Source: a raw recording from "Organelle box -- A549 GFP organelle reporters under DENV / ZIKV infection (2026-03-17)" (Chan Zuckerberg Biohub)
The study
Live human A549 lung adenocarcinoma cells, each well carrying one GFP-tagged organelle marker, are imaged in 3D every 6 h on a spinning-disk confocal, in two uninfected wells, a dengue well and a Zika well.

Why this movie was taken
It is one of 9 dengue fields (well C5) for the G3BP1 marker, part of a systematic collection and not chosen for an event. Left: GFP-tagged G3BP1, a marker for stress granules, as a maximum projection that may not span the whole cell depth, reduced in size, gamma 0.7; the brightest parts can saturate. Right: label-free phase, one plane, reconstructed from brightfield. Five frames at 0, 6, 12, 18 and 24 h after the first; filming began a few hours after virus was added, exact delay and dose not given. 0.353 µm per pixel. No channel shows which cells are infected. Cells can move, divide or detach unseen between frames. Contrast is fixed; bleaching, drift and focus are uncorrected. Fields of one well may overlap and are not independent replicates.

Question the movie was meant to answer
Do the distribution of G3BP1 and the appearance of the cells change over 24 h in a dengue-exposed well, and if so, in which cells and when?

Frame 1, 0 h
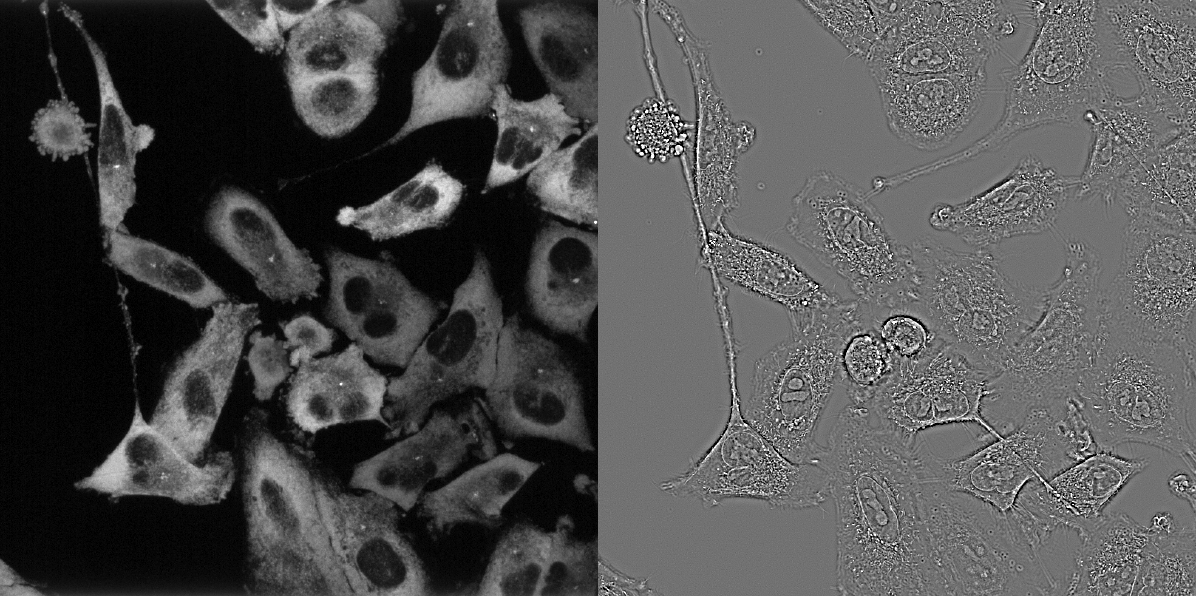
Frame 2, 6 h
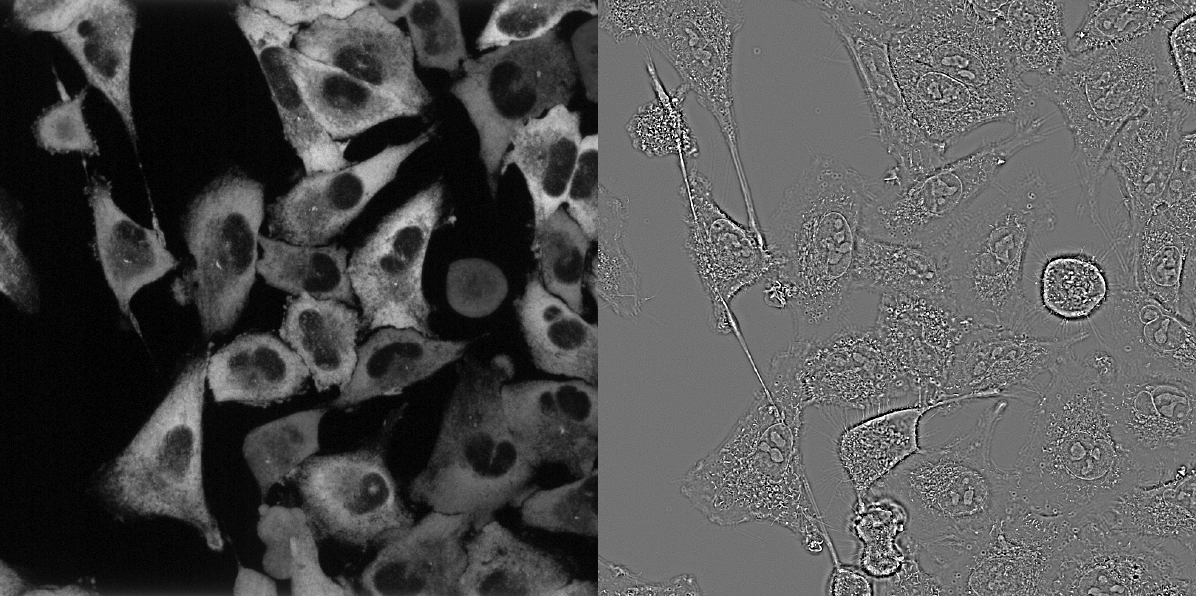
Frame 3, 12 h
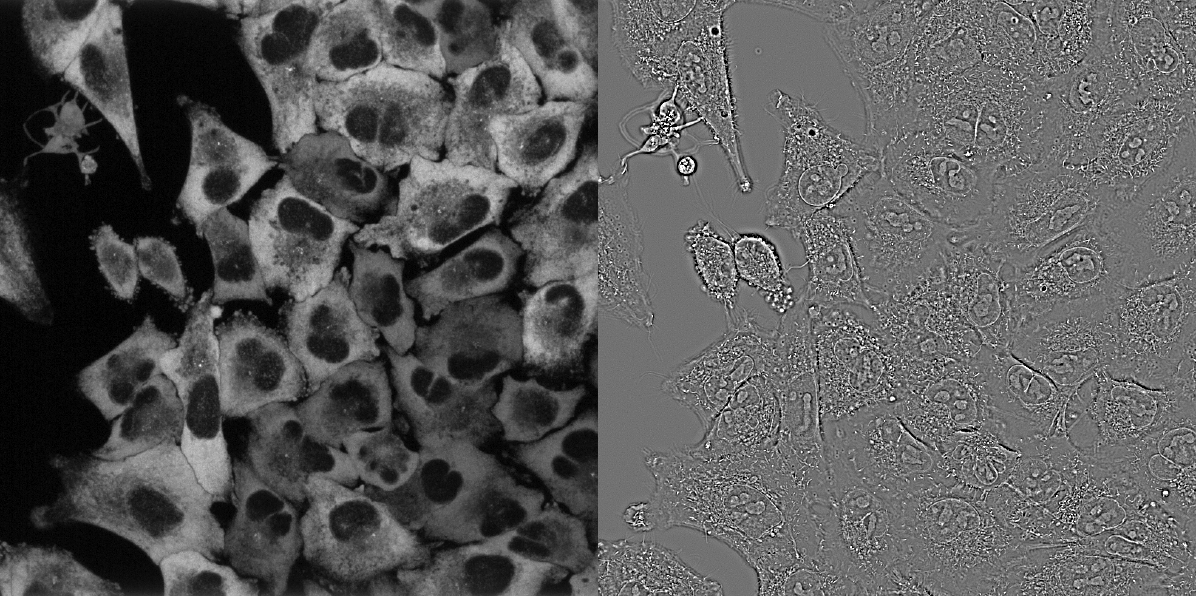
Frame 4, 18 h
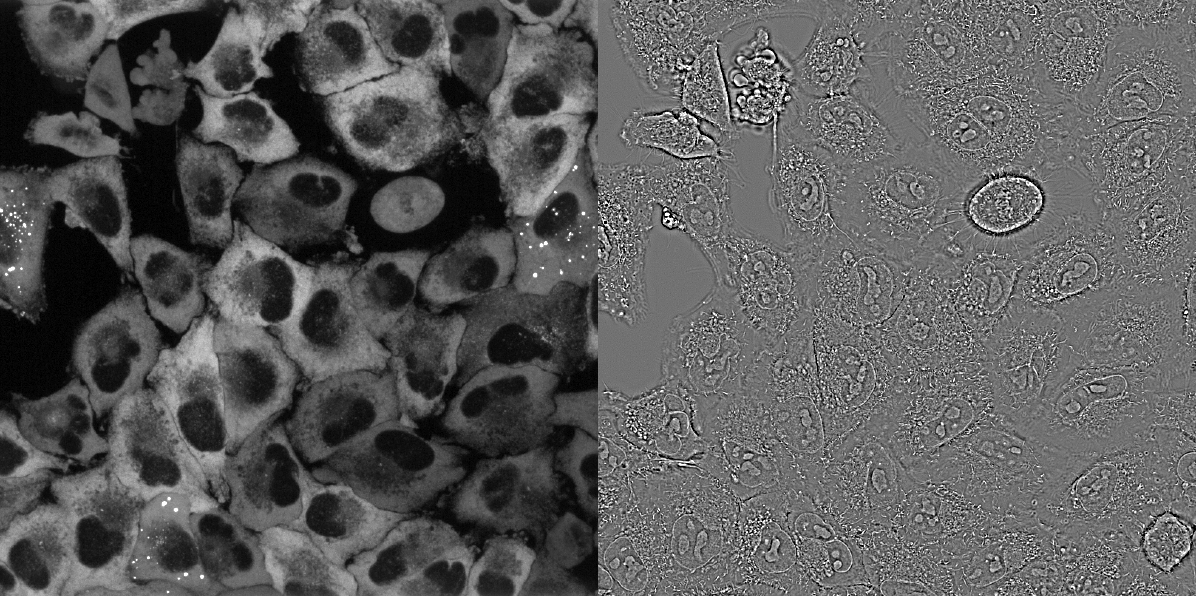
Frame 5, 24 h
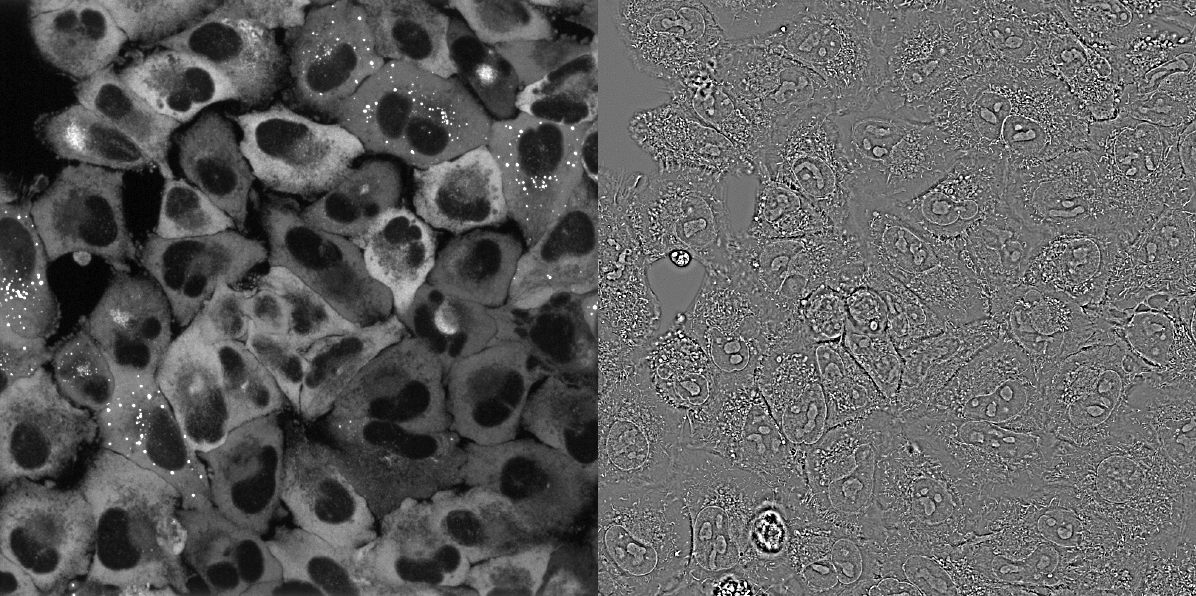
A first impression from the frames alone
Single compact juxtanuclear G3BP1 patch as an alternative to scattered granules. Seen: a few cells gather G3BP1 into one bright patch beside the nucleus, in places cupped by it. In two of them the remaining cytoplasm is rather dim. The earlier notes found no such patches in two uninfected fields at this time. Known: dengue replicates on perinuclear ER, and dengue RNA can bind G3BP1. Inference: viral RNA or replication membranes may collect G3BP1 at one site and so compete with granule assembly, making two outcomes of infection. An aggresome or centrosomal accumulation would look similar.

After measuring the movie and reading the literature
Stress-granule protein gathers beside nucleus in virus-exposed cells
After 24 hours of filming, about 11 of 192 cells in three dengue-exposed fields, and none of about 135 in two uninfected fields, had gathered the stress-granule protein G3BP1 into a large bright patch beside the nucleus, for reasons this movie cannot show.

First, what could not be tested: no channel marks infection, viral RNA, vimentin or the centrosome, frames are 6 h apart, and each virus has one well. The cause of the patches is therefore open.

The patches themselves are real. At 24 h the three cells named by the reader, and a fourth, have a juxtanuclear G3BP1 patch peaking 2.7-8.5 times above their own cytoplasm, with 19-45 µm² above twice that level. One is a smooth crescent cupped by a lobed nucleus; others are grainy. Few pixels are saturated. A maximum projection could stack granules from several depths into a grainy cluster, but it does not easily explain the crescent or the difference from controls.

They repeat in the fields opened. Requiring 15 µm² above twice cytoplasm, at 24 h there are 4 of ~66, 6 of ~59 and 1 of ~67 cells in three dengue fields, 3 of ~78 in one Zika field, and 0 of ~135 in two uninfected fields. The cutoff was set after seeing the values, patches were picked by eye and not blind, and cell numbers are rough. Against the claim, one uninfected spot at 18 h reaches 14.3 µm², larger than 7 of the 25 virus picks, and half-maximum area alone does not separate it. Most uninfected cells flagged have a sharp spot of 1-2 µm in a similar place, so the patch may be an enlargement of something normal.

Are patches an alternative to scattered granules? Not settled. In dengue, 14 of 18 picked patches had 4 or fewer bright foci around them, which fits the reader; but 4 of 18, and 5 of 7 in Zika, had 6-16. Both forms can therefore share a cell, at least in the Zika field, although focus counts may include neighbours and granule-only cells were not scored. Dim cytoplasm is weak evidence for draining of G3BP1: a dim cell in nearly the same place at 18 h, probably the same one, had no patch.

The reading as viral replication sites has precedent. The nearest paper opened shows G3BP1 moving onto Zika dsRNA and co-purifying with replication complexes in fixed Huh7 cells; another shows G3BP1 with dengue RNA. Dengue also compacts vimentin beside the nucleus, so a caged or aggresome-like site is as plausible, and may be the same place. What remains new is the large live patch in dengue-exposed A549 cells. The record has no paper. I call it a new case of a known kind. Staining for dsRNA, NS3, vimentin and pericentrin in replicate wells, plus imaging every few minutes, would decide.

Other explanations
1. Aggresome-like or centrosomal gathering without replication membranes, about 0.35; may be the same place as replication sites. For: single juxtanuclear site, smaller spot there in uninfected cells, dengue compacts vimentin near the nucleus. Not tested here.
2. Two alternative outcomes, patch or scattered granules, with competition (the reader's form), about 0.15. For: in dengue, 14 of 18 picked patches had 4 or fewer bright foci 12-36 px away. Against: 4 of 18 dengue and 5 of 7 Zika patches had 6-16 (the window can include neighbours). A relative threshold gives 8 or more in 6 of 18 dengue. Exclusion was not tested statistically, since granule-only cells were not scored, so a tendency in dengue remains open.
3. Sequential states, granules merging into a patch or the reverse, about 0.3, compatible with the others; 6 h steps prevent tracking.
4. Projection or thickness: a maximum projection can stack granules at several depths into one apparent cluster. Possible for grainy clusters, about 0.1; it does not easily give a smooth crescent or the difference from uninfected fields.
5. Well, crowding or culture-age effect, about 0.15: one well per virus.
6. Enlarged normal centrosomal spot: supported by the 14.3 µm² uninfected spot; about 0.1 as a full explanation.

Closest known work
PMC6613768 (opened passages) is nearest: in Zika-infected Huh7 at one day, G3BP1 changes from diffuse to strongly colocalised with dsRNA and co-purifies with replication complexes (its Fig. 5 caption suggests such an image). Same: flavivirus, one day, G3BP1 redistribution. Differs: Zika, fixed Huh7, viral markers present. Left as new: the several-micrometre juxtanuclear patch seen live in dengue-exposed A549.
PMC4081823 (opened passages): G3BP1 colocalises with DENV-2 RNA in HuH-7, including sfRNA puncta; not one patch.
PMC10830107 (opened passages): dsRNA gives RNase L-dependent G3BP1 bodies in A549; condensates of WNV, Zika and SARS-CoV-2 RNA.
PMC13336449 (opened passages): sfRNA condensates about 1 µm contain G3BP1; a juxtanuclear sfRNA concentration is called replication organelles and masked out.
PMC12968617 (opened passages): DENV-2 compacts vimentin beside the nucleus near Env; no G3BP1 in passages read.
PMC8177694 (opened): no match for G3BP1 or perinuclear.
PMC12282152 (abstract only): an arterivirus recruits G3BP1 to replication sites without stress granules.

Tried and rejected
Top-hat and half-maximum detectors mostly picked edges and blebs. The sector detector was better but mixed in granule groups and missed (445,325). Half-maximum area did not separate patches from one uninfected spot, so area above twice same-cell cytoplasm was used, with a post hoc cutoff. DENV_8 sites (145,455) and (148,300) had ratios below 1.3 and were dropped. Outside-focus counts depend on threshold and can include neighbours. No depletion budget was made from a projection. Backward tracking to 18 h was not reliable. A last search was refused.

